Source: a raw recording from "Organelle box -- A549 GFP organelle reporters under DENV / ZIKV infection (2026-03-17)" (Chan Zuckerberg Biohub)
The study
Live A549 human lung adenocarcinoma cells, each well carrying one GFP-tagged organelle marker, were imaged in 3D every 6 h on a spinning-disk confocal in two uninfected wells, a Dengue-virus well and a Zika-virus well. The collection lets organelle markers be compared across these conditions; this field was not chosen for what it shows.

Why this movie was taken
It is one of 8 fields with this marker from the Zika well, D1; fields of one well may overlap and are not independent replicates. Left: GFP-tagged NPM1, a nucleolus marker, as a maximum projection that may not span the cells' whole depth (gamma 0.7; brightest parts can saturate; fixed contrast). Right: label-free phase, one plane, same field. 0.353 µm per pixel. Five frames, at 0, 6, 12, 18 and 24 h after the first; filming began a few hours after virus was added, dose not given. No channel reports which cells are infected. Cells can move, divide or detach unseen between frames. Bleaching, drift and focus were not corrected.

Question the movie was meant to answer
In a well given Zika virus, do the NPM1-GFP signal, the nuclei and the cells in phase change over 24 h, and if so, how and when?

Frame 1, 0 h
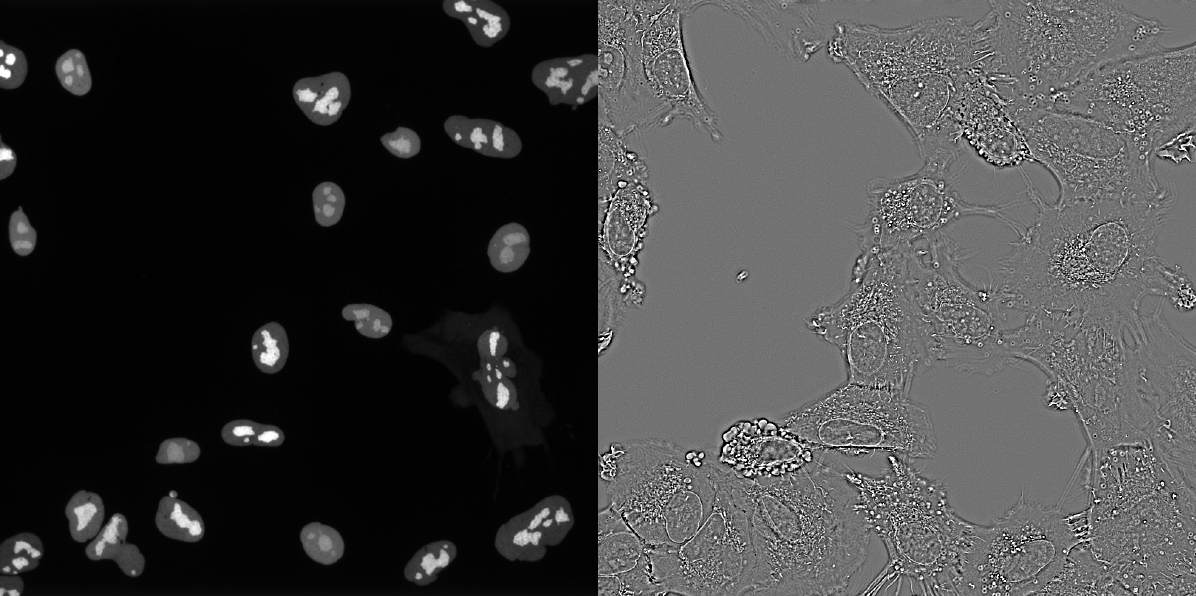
NPM1 is an abundant protein of the nucleolus's granular component, where it forms a liquid-like, constantly exchanging scaffold for late ribosome assembly. In other cells, stress or blocked rRNA synthesis releases it into the nucleoplasm, so its partitioning reports nucleolar state. Zika is an RNA virus that replicates on ER membranes in the cytoplasm, though some flavivirus capsids are known to bind nucleolar proteins, NPM1 among them (PMC5294983). The movie therefore asks whether cytoplasmic infection alters the nucleolus and cell survival.

A few hours after virus addition, most A549 cells are flat, spread and adherent beside open gaps. Many nuclei hold NPM1 in one to several bright, irregular nucleoli above a dim nucleoplasm, as expected for active ribosome production. One cell has a lobed or fragmented nucleus and faint cytoplasmic NPM1, probably after faulty division.

Nearly half the whole nuclei partition NPM1 differently, with nucleoli about half as bright over a brighter nucleoplasm. Three contracted cells covered in bubble-like vesicles or blebs have small nuclei of this kind, but so do flat, spread cells with smooth oval nuclei. Uninfected wells hold the same two states, with few nuclei in between, so this looks like a feature of the cell line rather than a viral effect. Stress or a different tag insertion are guesses; expression level alone would not readily dim the nucleolus and brighten the nucleoplasm. Infection status is unknown and dying cells occur in any culture, so this variation is the baseline.

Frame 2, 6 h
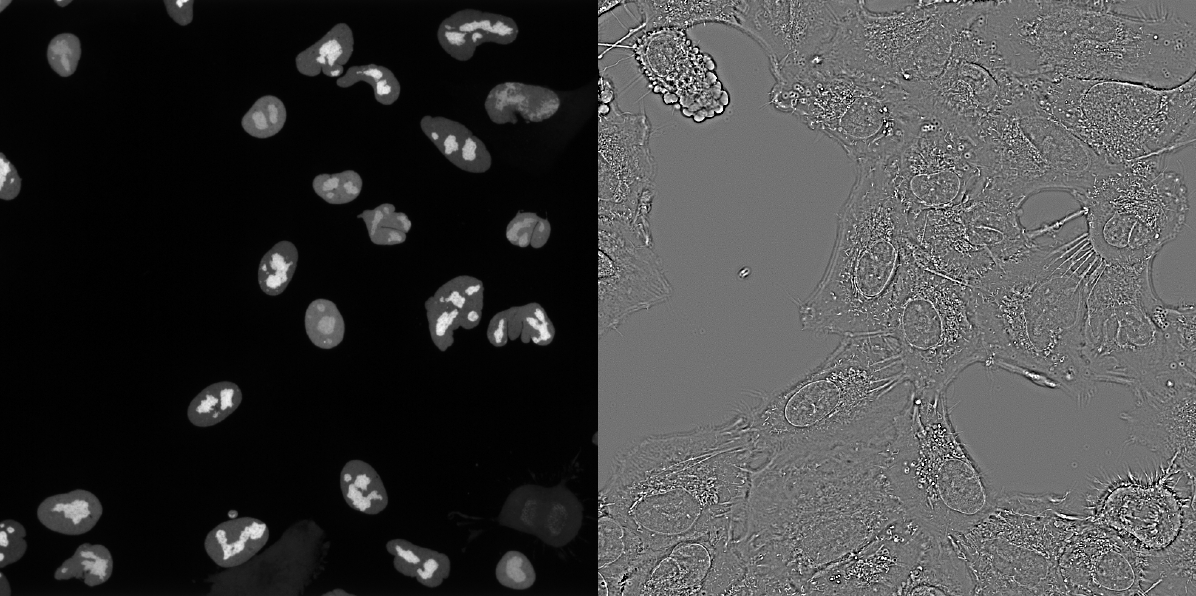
Most cells keep making ribosomes through this interval: many nuclei still hold NPM1 in bright, irregular nucleoli, so there is no general nucleolar release. The low-contrast state persists in a similar minority, including flat, spread cells with smooth oval nuclei, so it is not simply a sign of injury. Contracted, blebbing cells are fewer, one clear case against three; the others may have detached, moved or re-spread.

Several nuclei are now deeply cleft, folded or bent, some with bright nucleoli intact. The change is modest: strongly indented outlines are still a small minority, 4 of 21 nuclei against 3 of 17 at 0 h. Zika is known to gather ER and cytoskeleton beside the nucleus, which could indent it, but traction in migrating cells or faulty division could too.

The cells are dividing. One rounded, spiky-edged cell is just beginning to pinch at its waist; its NPM1 is dim throughout but enriched on two parallel plates, as expected in late anaphase or telophase, when NPM1 released from dissolved nucleoli coats the separating chromosomes (PMC4032110). Another nucleus holds NPM1 as a patchy network with faint cytoplasmic signal, perhaps nucleoli reassembling after division, or stress.

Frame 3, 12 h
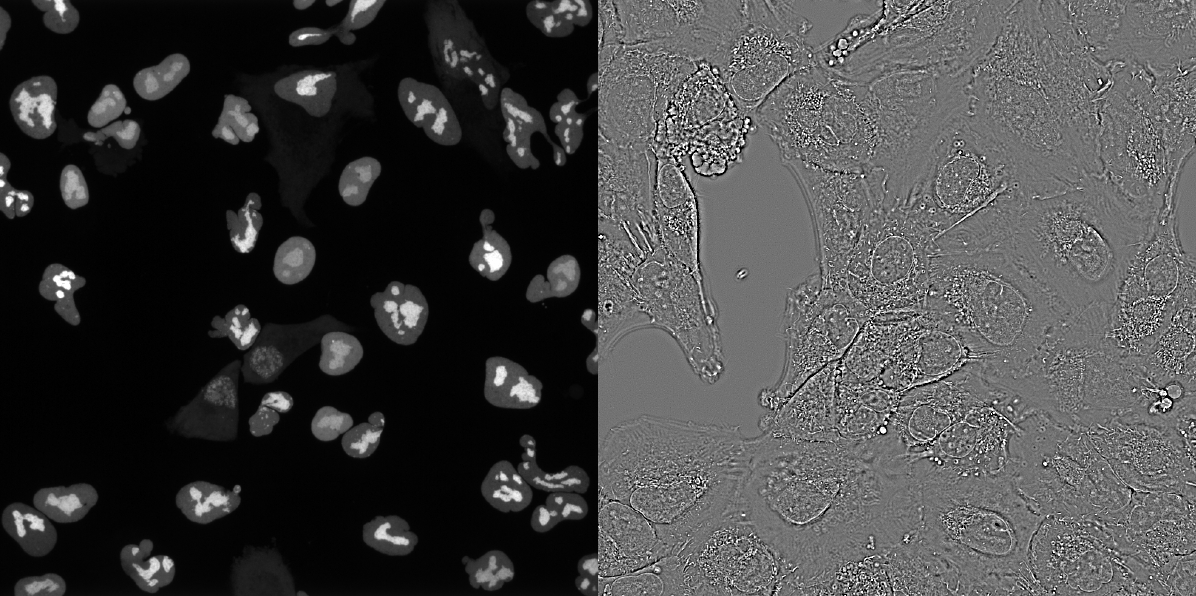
Nuclear distortion spreads over this interval while nucleoli hold together. Many nuclei now carry lobes, pinched-off buds or narrow tails: strongly indented outlines rise from 4 of 21 at 6 h to 12 of 34. Most still concentrate NPM1 in bright nucleoli, some of it inside the lobes, so the envelope rather than ribosome assembly seems affected. In phase, some indented nuclei wrap around granule-rich cytoplasm. In another human line, Zika gathers ER into a compartment beside the nucleus and bends it into a bean shape, in a minority of infected cells by 12 h (PMC8699624). Uninfected fields at this time have fewer indented nuclei, 8 of 39, which fits, but infection is unmarked and crowding, migration or faulty division could contribute.

The cells are also still cycling. Two neighbours with a straight shared border hold NPM1 as fine nuclear speckles with faint cytoplasmic signal, as expected of sister cells in early G1, when NPM1 returns through prenucleolar bodies. A few other cells show cytoplasmic NPM1 around formed nucleoli; in one, the nucleoplasm is hardly brighter than the cytoplasm, perhaps because its envelope leaks.

Cells spread into the gaps, from about a fifth of the field open to a tenth or less, and nuclei are more numerous, probably too many for division alone, so migration likely contributes. Low-contrast nucleoli persist in smooth nuclei; blebbing remains rare.

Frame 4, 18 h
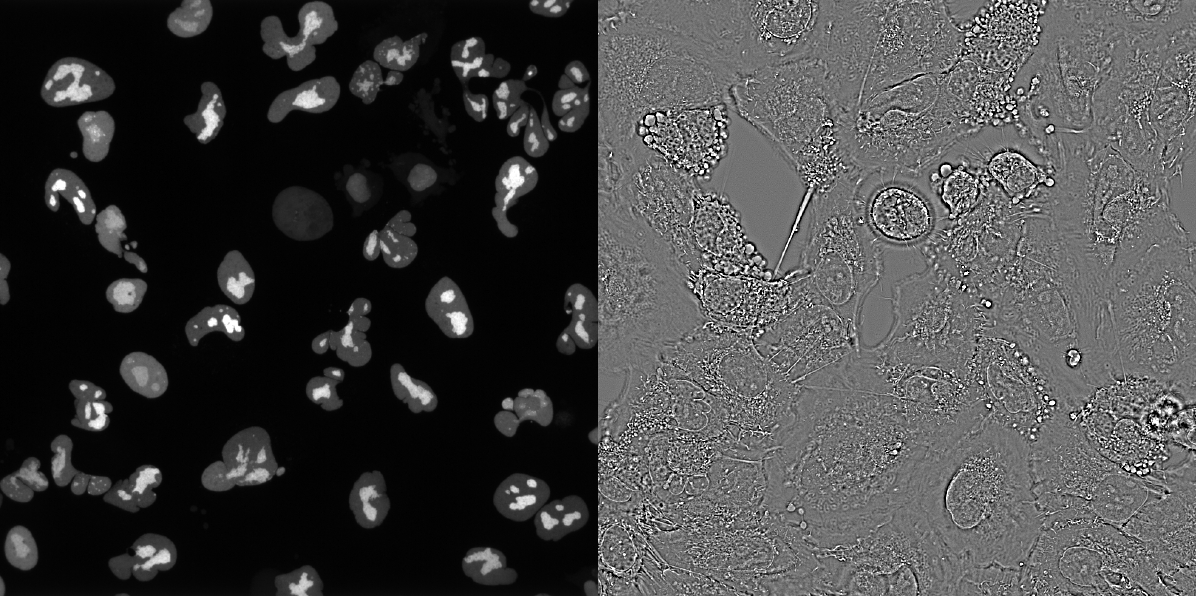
Nuclear deformation deepens over this interval, while nucleoli mostly hold together. About half the nuclei, 20 of 36, are now strongly indented, and many are split into several lobes or hold detached-looking pieces, some with their own NPM1-bright nucleolus, so ribosome assembly sites appear to be partitioned rather than dissolved. Uninfected fields stay far lower at this time, 7 of 49. Several nuclei curve around granule-rich cytoplasm, so Zika-driven ER and cytoskeletal remodelling is a plausible cause, but nothing here marks infection, and faulty division could also give separate pieces.

Cell injury is now more evident: contracted, granule-packed cells edged with bubbles have gone from rare to several, notably beside the shrinking gap. Several of their nuclei are small or fragmented, with weak nucleolar contrast. Across the field, however, the low-contrast state has not become commoner, so the injury brings no general release of NPM1. Bubble-edged cells had such nuclei from the start and also appear, though fewer, in uninfected wells; perhaps cells in this state are simply more prone to injury.

Division continues. A smooth, round cell holds dim NPM1 throughout, as expected in mitosis, and beside it two small rounded cells with surface blebs have diffuse nuclear NPM1 without clear nucleoli, probably new daughters re-importing it.

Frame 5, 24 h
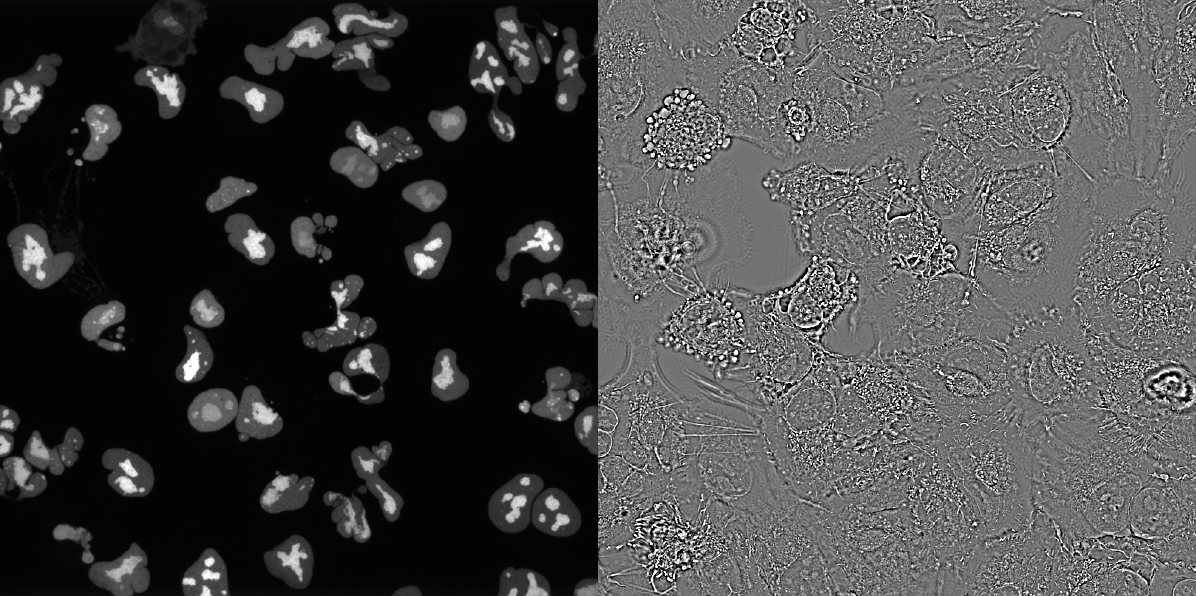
Cell injury persists over this interval without a general collapse of nucleoli. Around the gap are vesicle-covered, contracted cells, two of which appear to be the same cells seen at 18 h, judging by their nuclei and fragments, so this state can last hours. One cell, blebbing, holds round vacuoles that exclude NPM1-GFP, with diffuse cytoplasmic signal around a small, faint nucleus, suggesting envelope leakage or failed import. Large ER-derived vacuoles are known in Zika-induced, paraptosis-like death (PMC6971992), but surface bubbles alone are not specific, since uninfected wells have them too. A collapsed cell leaves dim, beaded threads, probably retraction fibres.

The nucleoli of the vesicle-covered cells form weak clusters of small spots. Their contrast is no lower than that of low-contrast nuclei at 0 h; what differs is the scattering. Several lobed nuclei elsewhere also carry four or more small NPM1 foci, 6 of 35 against none at 0 h, so some nucleoli are probably fragmenting, though a few uninfected nuclei show such foci.

Other nuclei stay lobed yet hold bright nucleoli. One curls into a ring around a granular body in phase, perhaps viral ER or an engulfed cell remnant. Deformation looks sustained rather than clearly worse, 18 of 35 nuclei, against 12 of 66 in uninfected fields and 9 of 23 in one Dengue field. No clear mitosis is visible now.

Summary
NPM1 condenses in the nucleolus's granular component, where ribosomes are assembled, so its partitioning reports nucleolar state. Zika replicates in the cytoplasm, so any nuclear effect would probably be largely indirect.

At 0 h, most A549 cells were spread beside open gaps, with mainly compact nuclei and bright, irregular nucleoli; a few cells were already blebbing. At 6 h, several nuclei were cleft or bent, a modest change. By 12 h, many had lobes, buds or tails, and at 18 h many were multilobed or in apparent pieces, some with their own nucleolus. This persisted at 24 h without clear worsening. Strongly indented nuclei numbered 3 of 17, 4 of 21, 12 of 34, 20 of 36 and 18 of 35. Nucleoli mostly stayed condensed, so nuclear shape changed far more than NPM1 retention.

Cells kept dividing, with a late anaphase or telophase at 6 h, likely early-G1 sisters at 12 h, and a round mitotic-looking cell beside probable daughters at 18 h. Nuclei nearly doubled and open space fell from about a third of the field to a few percent, probably through division and migration. Vesicle-covered, contracted cells became rare at 6–12 h, then more numerous at 18–24 h.

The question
Partly answered. Nuclear shape changes more in the Zika well than in uninfected wells, but single cells cannot be called infected.

- NPM1: no general nucleolar loss occurs in any frame. Diffuse, speckled or cytoplasmic signal is confined to a minority of cells, many of them dividing or injured. Low-contrast nuclei are about as common as in uninfected fields (31% against 27%, all times pooled). Small scattered foci appear in a few nuclei from 12 h.
- Nuclei: deformation is the clearest change, widespread by 12 h and pronounced at 18–24 h. A second field of the same well agrees. At 24 h, pooled counts were 35 of 71 nuclei in two Zika fields, 12 of 66 in three uninfected fields and 9 of 23 in one Dengue field. Crowding alone seems insufficient: an uninfected field nearly as dense at 24 h as this one at 12 h had 6 of 30, against 12 of 34 here.
- Phase: cells crowd into the gaps, as they do without virus, and injured cells increase at 18–24 h. Because some were present at 0 h and in uninfected wells, this trend is weaker.

There is one Zika well, its fields are not independent, it began more crowded than the controls, touching nuclei can count as one indented shape, and 6 h gaps prevent most cells from being followed. Density-matched wells with an infection marker are needed.

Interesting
1. Nuclei curve around a granule-rich cytoplasmic centre. Granules fill the hollows of several kidney-shaped nuclei, and the ring-like nucleus at 24 h encloses a granular body. In another human line, Zika builds a toroidal ER compartment beside a bean-shaped nucleus, commoner at 24 h than at 12 h, with Dengue slower (PMC8699624). The timing here fits, but uninfected wells also have some concave nuclei. High confidence in the shapes, moderate that Zika raises their frequency, low for any one cell. Test by staining viral NS3 or dsRNA, lamin and microtubules, with faster imaging.

2. Two NPM1 partitioning states coexist from 0 h, with or without virus. Some nuclei combine nucleoli about half as bright with a nucleoplasm about half as bright again, and few lie between. Expression level alone should not readily move the two in opposite directions; a tag variant, a subclone or lower rRNA synthesis may fit better. Several bubble-covered cells, in uninfected wells too, have this state. High confidence in the pattern, low in the cause. Test with nascent-RNA labelling, untagged NPM1 staining and FRAP.

3. Some nuclear pieces contain nucleoli; others seem to lack them. Pieces with nucleoli may carry rDNA, but thin bridges could be missed and NPM1 can condense without rDNA. Low confidence. Test with 3D DNA and lamin imaging plus rDNA FISH.

